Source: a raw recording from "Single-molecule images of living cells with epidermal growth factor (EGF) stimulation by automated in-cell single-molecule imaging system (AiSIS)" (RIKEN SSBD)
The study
A microscope automatically finds, focuses and images living CHO-K1 (Chinese hamster ovary) cells across the inner 60 wells of a 96-well plate, one short movie per well. In the group's paper the cells were serum-starved and a robot added EGF or mock solution.

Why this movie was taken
It is one field of that plate series (33 wells available here), collected to record receptors at the single-molecule level in many wells. Grey is GFP-tagged human EGF receptor (inferred) in the basal plasma membrane, by TIRF with 488 nm light. A spot may be one receptor, a cluster or unresolved neighbours. This well's EGF dose (or mock) is unknown; 'AD' in the file name may mean after addition, with unknown delay. No addition is recorded during the movie. Single panel, 512 x 512 pixels, 37 µm across (0.072 µm per pixel); 100 consecutive frames, 33 ms apart, 0 to 3.3 s. Scaled to 8 bits (brightest spots may be clipped), lightly smoothed, fixed contrast, no time binning or photobleaching correction. Brightness cannot be compared between movies.

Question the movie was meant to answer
How are EGFR-GFP spots distributed on the basal membrane, and how do their number, brightness and positions behave over about 3 s?

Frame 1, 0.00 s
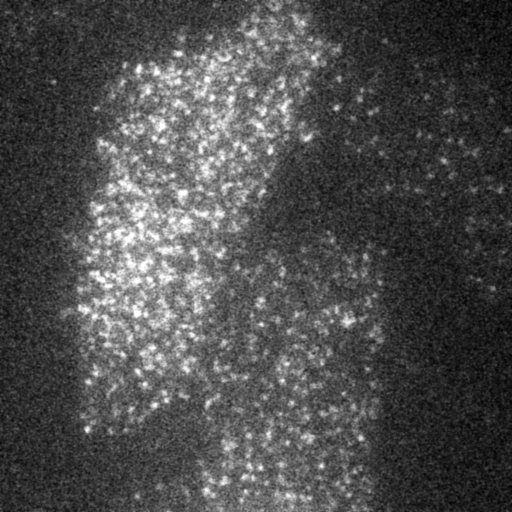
EGFR sits in the plasma membrane as a single-pass receptor, with its ligand-binding domain outside the cell and a kinase and tyrosine-rich tail inside. In work elsewhere, unliganded receptors diffuse mostly as monomers with some preformed dimers; EGF stabilises active dimers, whose phosphorylated tails recruit adaptors such as Grb2, and these receptors cluster, slow down and enter clathrin-coated pits. CHO-K1 cells have little or no EGFR of their own, so the GFP-tagged receptor should make up nearly the whole population. TIRF restricts the view to receptors in membrane close to the glass, and the next 3 s can test how they move, merge, split or disappear.

At the start, at least two and probably three neighbouring cells carry very different receptor densities. One elongated cell is so crowded that many of its spots overlap; the cell beside it holds fewer, better-separated spots, and sparse spots beyond the gap probably belong to a third, low-expressing cell. This probably reflects variable expression, though looser adhesion would also dim a cell. Receptors cover each footprint unevenly, and the brighter patches could be clusters or unresolved neighbours. One still frame cannot show mobility, and with the EGF dose unknown, it cannot show whether these receptors are ligand-bound.

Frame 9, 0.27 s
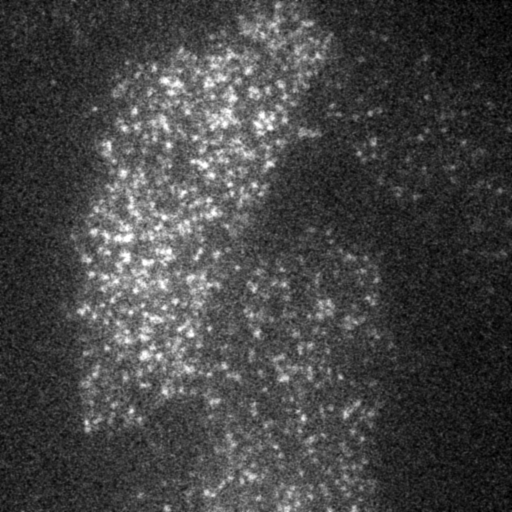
EGFR is moving laterally in a membrane whose cell footprints stay put. Within 0.27 s most spots in the crowded cell have rearranged, and few can be matched one to one, while the cell edges hardly shift. Published EGFR diffusion coefficients, around 0.1-0.3 µm²/s, would carry a receptor roughly 0.3-0.6 µm in this time, close to the spacing between spots here, so diffusion could explain the reshuffling, with GFP blinking and noise adding to it. A few spots stay near their starting places, including those at the crowded cell's lower tip and along its margin, so some receptors are probably confined or clustered, or edge membrane holds them.

The crowded cell also dims slightly, opening darker gaps between spots. Photobleaching is the likeliest cause, since endocytosis usually takes tens of seconds. Small groups of bright spots form in both main cells, but passing neighbours could produce these without dimerisation.

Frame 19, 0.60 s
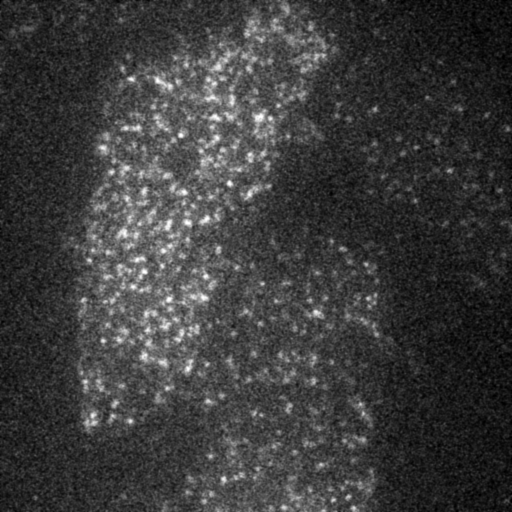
EGFR keeps diffusing while bleaching thins the visible population, and a few membrane sites hold signal longer than their surroundings. The crowded cell's fine spot pattern is still clearly recognisable after 0.07 s but only weakly after 0.33 s, whereas noise on the bare glass is already unrelated after 0.07 s. Movement is therefore a better explanation for the reshuffling than camera noise, though blinking still contributes. The spreading of that pattern corresponds to an apparent diffusion coefficient of very roughly 0.1-0.2 µm²/s, held receptors included.

Against this turnover, the crowded cell keeps a patch roughly 1.5 µm wide near its inner margin, and smaller ones on its outer margin and at its lower tip. The spots within the inner patch rearrange, so it is probably a small area that retains or repeatedly receives receptors, such as a cytoskeletal corral, a clathrin-rich region or a membrane fold near the glass, rather than one rigid cluster.

The crowded cell has lost about a quarter of its signal since the start and its spots separate better, while its outline holds. That fits photobleaching; retraction or internalisation would be a poor match. No lasting merger, which dimerisation might produce, can be followed here.

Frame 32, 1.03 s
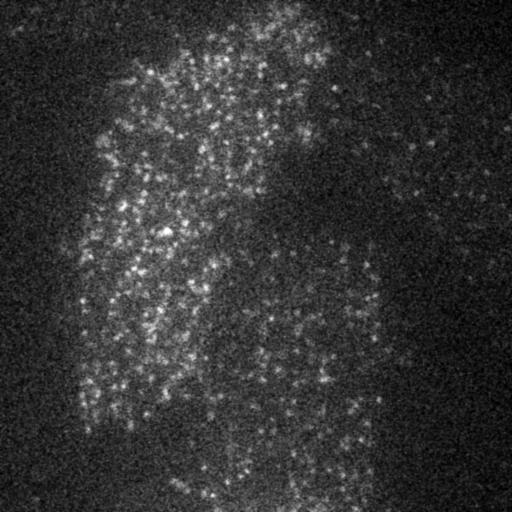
EGFR goes on diffusing and bleaching, and the inner-margin patch proves less durable than it looked, while some single spots prove more durable. That patch has thinned to a few separate spots by 1.03 s. It now reads better as a short-lived crowd of receptors than as a fixed trap, which weakens my earlier suggestion of a corral or clathrin-rich region there. By contrast, at least three single spots in the crowded cell's interior have kept their places since the start while the pattern around them reshuffles, so some receptors away from the edges are held.

In the middle of that cell, one spot becomes the brightest around at 0.97 s and stays so at 1.03 s, after neighbouring spots lay close together. Receptors may have met, even clustered, but unresolved neighbours passing through would look the same.

A receptor-poor area about 2 µm across stays at about 70% of the cell's average while spots around it turn over. The membrane there probably arches away from the glass or excludes receptors, although diffusion might need more than this 0.4 s to fill such a gap. Both main cells dim within steady outlines, so bleaching still explains the loss best.

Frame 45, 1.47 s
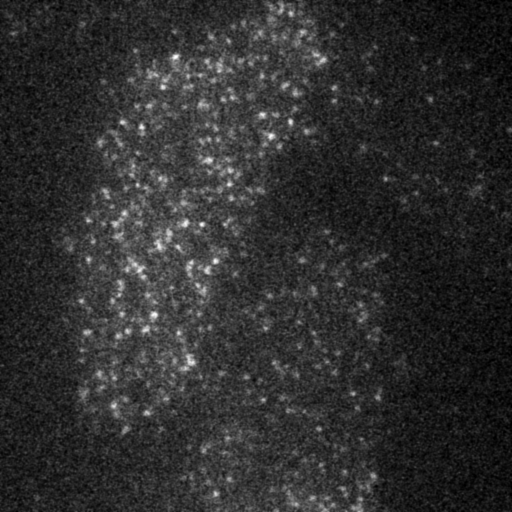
EGFR keeps diffusing, and the bright spot in the middle of the crowded cell breaks up. It stays compact to 1.10 s, shows as at least two adjacent spots by 1.17 s, spreads into a short row by 1.27-1.40 s, and leaves only separate, dimmer spots by 1.47 s. Bleaching alone would have dimmed it in place, so it was probably several receptors crossing within the optical resolution, or a loose cluster dispersing. That weakens the idea of stable clustering there.

Elsewhere receptors settle: at the upper edge a bright spot appears at about 1.3 s, where no comparable spot had lasted before, and then stays put to 1.47 s. Bleaching cannot add signal, so receptors probably arrived and were held, or the edge membrane came closer to the glass.

Some organisation lasts longer. The receptor-poor area remains dim, although diffusion over this added time should have begun filling it; arched or receptor-excluding membrane now looks more likely. On the lower inner margin, a small group of spots holds its place for the whole 0.44 s while neighbours turn over, so receptors are probably confined or repeatedly supplied there.

The main cells keep their outlines as their visible receptors thin further, still consistent with bleaching.

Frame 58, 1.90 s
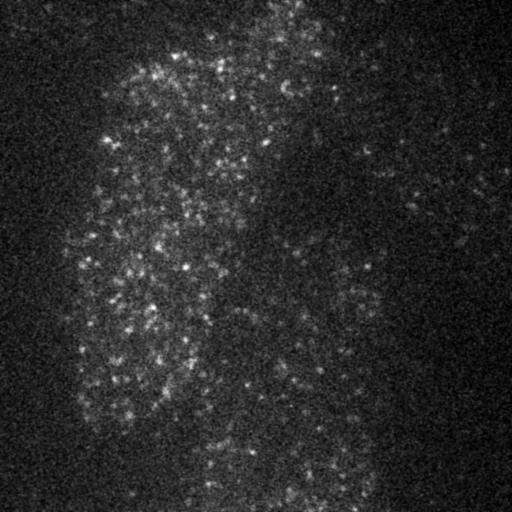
EGFR now separates more clearly into a mobile majority and a slow or held minority. Most spots turn over again, but one at the crowded cell's upper edge stays put throughout this 0.43 s, and one in its interior stays within about 0.3 µm even as a neighbouring row of spots disperses. Freely diffusing receptors would typically move 0.4-0.7 µm, so these are probably confined or clustered, although replacement by other receptors could look the same. The interior one, and others held since the start, show that cell edges cannot explain all the slow spots.

One of those long-held interior spots keeps a nearly constant brightness until 1.8 s and then vanishes in place within about 0.1 s. That is how a single immobile GFP bleaches, and it argues against steady replacement at that site.

On the outer margin, receptors gather: a faint spot brightens unevenly from 1.60 s, peaks around 1.83 s, and keeps a close neighbour at 1.90 s. Bleaching cannot brighten a spot, so receptors probably arrived there, or the membrane moved closer to the glass.

The lower inner-margin group persists but dims. Elsewhere EGFR continues to thin within steady outlines. Receptors switch among free, confined and immobile states with or without EGF in other work (PMC4648588), so slow spots do not reveal this well's dose.

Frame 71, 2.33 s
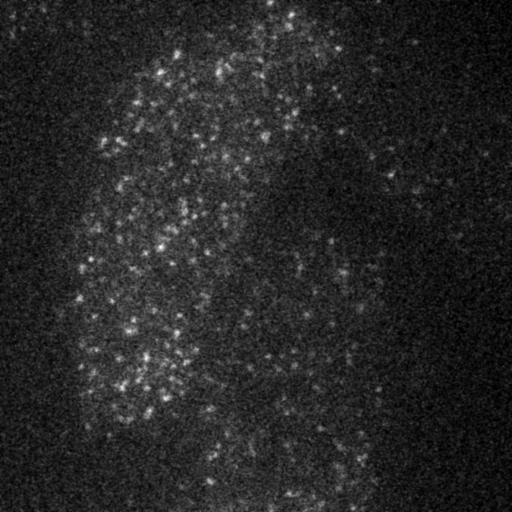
EGFR again splits into a mobile majority and a held minority, and the held receptors look more secure. One interior spot in the crowded cell remains within about 0.3 µm through this 0.43 s, while most surrounding spots turn over. One on the upper edge also holds. Staying put this long makes chance overlap less likely, so these are probably confined or clustered receptors, perhaps in a coated pit or cytoskeletal corral, although exchange at a fixed site would look similar. Another interior spot, held since the start, lost about 40% of its signal near 1.0 s and loses the rest at about 2.1 s; two receptors bleaching in turn at one site would do this, though this does not show that they were a dimer.

Receptors also crowd the cell's lower end. Its signal rises by about a tenth between 1.9 and 2.33 s, while the middle of the same cell loses about a fifth. Bleaching cannot do that, so receptors gathered there or that membrane settled closer to the glass.

The outer-margin gathering does not hold together: its bright pair dims and by 2.20-2.33 s becomes several weaker spots spread over roughly 2 µm. A stable cluster is now unlikely there.

By 2.27 s a diagonal row of spots extends from the held interior spot and persists to 2.33 s. Receptors could be lined up along a ridge or actin bundle, but chance alignment is equally plausible. The cell outlines remain steady.

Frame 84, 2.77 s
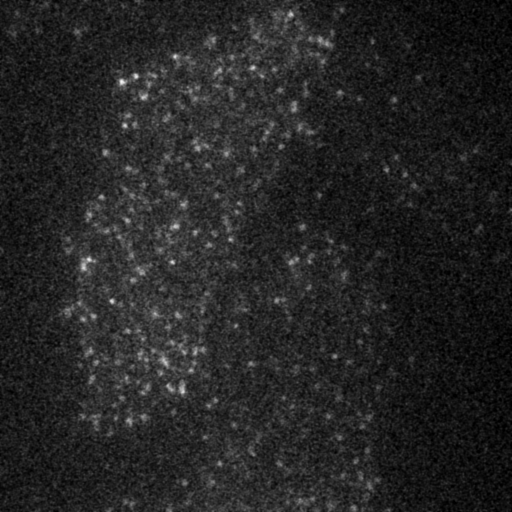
EGFR keeps its mobile majority, but which receptors are held changes. The bright interior spot in the crowded cell dims and spreads by about 2.5 s, after holding for about 0.9 s, and the diagonal row beside it breaks up. In other work the immobile state of EGFR lasts about one second and receptors can escape from coated pits (PMC4648588), so temporary confinement fits, while chance alignment becomes the better reading of the row.

At the upper edge, one spot stays within about 0.2 µm throughout this 0.43 s, and a site on the outer margin also keeps its signal as nearby spots turn over. Receptors there are probably confined, perhaps at adhesive or curved edge membrane, or are replaced as they leave. Two small interior spots do not move measurably at all. They are as broad as other receptor spots, and one has kept nearly the same brightness since the start, so immobilised receptors are the likely explanation.

Receptors gather at changing places. The crowd at the lower end peaks at about 2.3-2.5 s and then thins. A pair brightens at the crowded cell's upper outer corner after 2.63 s and is still there at 2.77 s, and a small group at the neighbouring cell's near end peaks around 2.70 s and then fades. Such encounters do not establish dimerisation. Outlines hold while both cells dim overall, still fitting bleaching.

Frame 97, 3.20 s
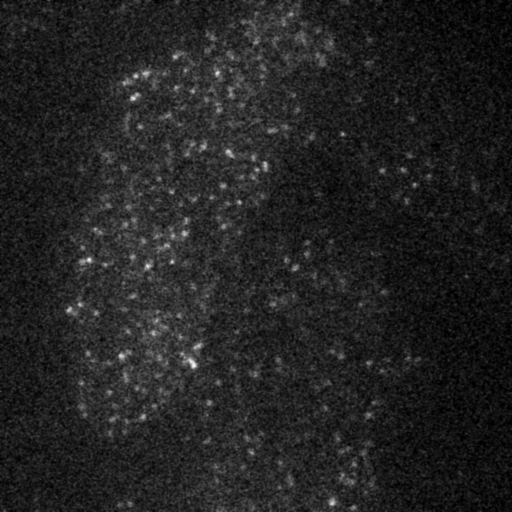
EGFR brightens abruptly at the crowded cell's lower inner margin while most other receptors keep reshuffling. No comparable bright spot is there at 2.90 s; one forms from 2.93 s, is compact and very bright by 3.00 s, and by 3.07 s has become a short streak up to about 1 µm long that stays until 3.20 s. Bleaching cannot produce this. The gain is worth at least two or three ordinary spots, and the membrane within about 1 µm shows no matching loss. A few receptors may have converged and been replaced by others, or a patch of membrane, a vesicle or a tubule may have moved closer to the glass; the movie cannot separate these. The 0.2 s seen so far does not establish signalling clusters.

Receptors still hold at the upper edge, along its outer corner and at the outer-margin site. Of the two motionless interior spots, one, in place since the start, disappears within about 0.1 s just after 3.00 s, as a bleaching or blinking immobile receptor would; the other persists. The receptor-poor area in the upper interior has come close to the cell's average since about 2.7 s, so no permanent barrier kept receptors out.

Over 3.2 s, EGFR is mainly mobile with a held minority and progressive bleaching, and the outlines stay steady. None of this reveals the EGF dose.

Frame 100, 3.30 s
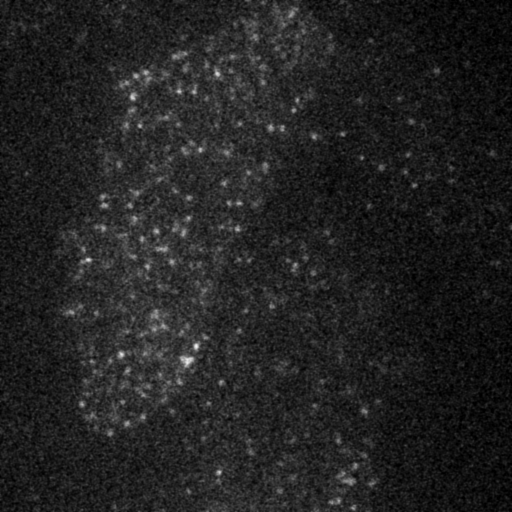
EGFR remains gathered at the crowded cell's lower inner margin, now for about 0.3 s. The gathering changes shape, from a streak at 3.20 s to a dimmer knot at 3.23 s, then a bright compact spot and finally a lobed patch nearly 1 µm wide, while a neighbouring spot along the margin sharpens. This suggests several mobile receptors sharing one small membrane area rather than a rigid cluster, and weakens the idea of a fixed linear fold. Membrane moving near the glass, or a vesicle, remains possible.

Over only 0.1 s, diffusion should carry most receptors 0.2-0.35 µm, and many spots do shift or reshuffle on that scale. Upper-edge receptors hold, the outer-margin site flickers in place and one interior spot remains motionless. The movie therefore ends with mostly mobile EGFR, a held minority and transient gatherings, within steady outlines; dimerisation and EGF dose stay unresolved.

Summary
EGFR spans the plasma membrane once. In work elsewhere, EGF stabilises active dimers that recruit adaptors, cluster, slow down and enter coated pits. TIRF shows only the receptors in membrane near the glass. At 0 s, neighbouring cells carried very different receptor densities, probably because of variable expression. By 0.27 s most spots in the crowded cell had rearranged within steady outlines, as expected if most receptors diffuse freely. Visible receptors then thinned in both main cells to about 35% of the starting signal by 3.30 s, at similar rates, best explained by photobleaching. A minority stayed in place: some interior spots held from 0 s and then vanished in abrupt steps (1.8 and 3.0 s, and one in two steps near 1.0 and 2.1 s), and a spot at the upper edge appeared at about 1.3 s and held to the end. Receptors also gathered for a time: a bright spot in the middle of the crowded cell (about 0.97-1.10 s) broke up by 1.47 s, an outer-margin pair (about 1.83 s) dispersed by 2.33 s, and the lower end regained signal from 1.9 s, peaking at 2.3-2.5 s. From 2.93 s the lower inner margin brightened abruptly and was still bright, changing shape, at 3.30 s.

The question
Largely answered for this field. Receptors are spread unevenly: dense in one cell, sparser in its neighbour and sparse beyond the gap. Resolved spots fall from about 400 to 135 in the crowded cell (initial overlap makes the first figure too low) and from about 140 to 27 in the part of its neighbour that was counted, while the typical spot dims by only about a fifth, so the change is mainly in number. Most positions reshuffle within a third of a second, with an apparent diffusion coefficient of very roughly 0.1-0.2 µm²/s. Yet about 60 sites in the crowded cell keep a spot for a second or more at some time in the movie; none do on the bare glass, and position-shuffled data give almost none. Bleaching masks any real loss from the membrane. Receptors per spot remain uncertain apart from a few stepwise losses, and dimerisation, ligand binding and EGF dose cannot be read from this movie.

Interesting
1. Some held interior spots keep a steady brightness and then disappear within about 0.1 s, and one loses its signal in two steps. The simplest reading is one or two immobile receptors at each site, bleaching in turn, rather than large clusters. Moderate confidence for immobility, low for the receptor number. Test by step counting in fixed cells and by imaging a clathrin marker at the same sites.

2. The crowded cell's lower end gained about a tenth in signal from 1.9 to 2.5 s while its middle lost about a fifth or more, and its lower inner margin brightened again from 2.93 s. Receptors may gather at this end, or its membrane may settle closer to the glass. The gain is clear; its cause is a guess. Test with a membrane dye plus clathrin and paxillin markers.

3. The crowded cell's rim keeps about 44% of its signal and its deep interior about 34%, so by 3.30 s the rim carries slightly more spots per area. Unbleached receptors may be diffusing in from dorsal membrane, which TIRF barely illuminates; slower edge receptors or uneven illumination could look similar. Low confidence. Test by bleaching the basal membrane and mapping recovery against distance from the edge.

4. Adjacent cells differ strongly in receptor density, which could alter ligand-independent dimerisation and EGF responses. The difference is clear, though looser adhesion could contribute; its consequence is a guess. Test by comparing density, mobility and Grb2 recruitment cell by cell at known EGF doses.

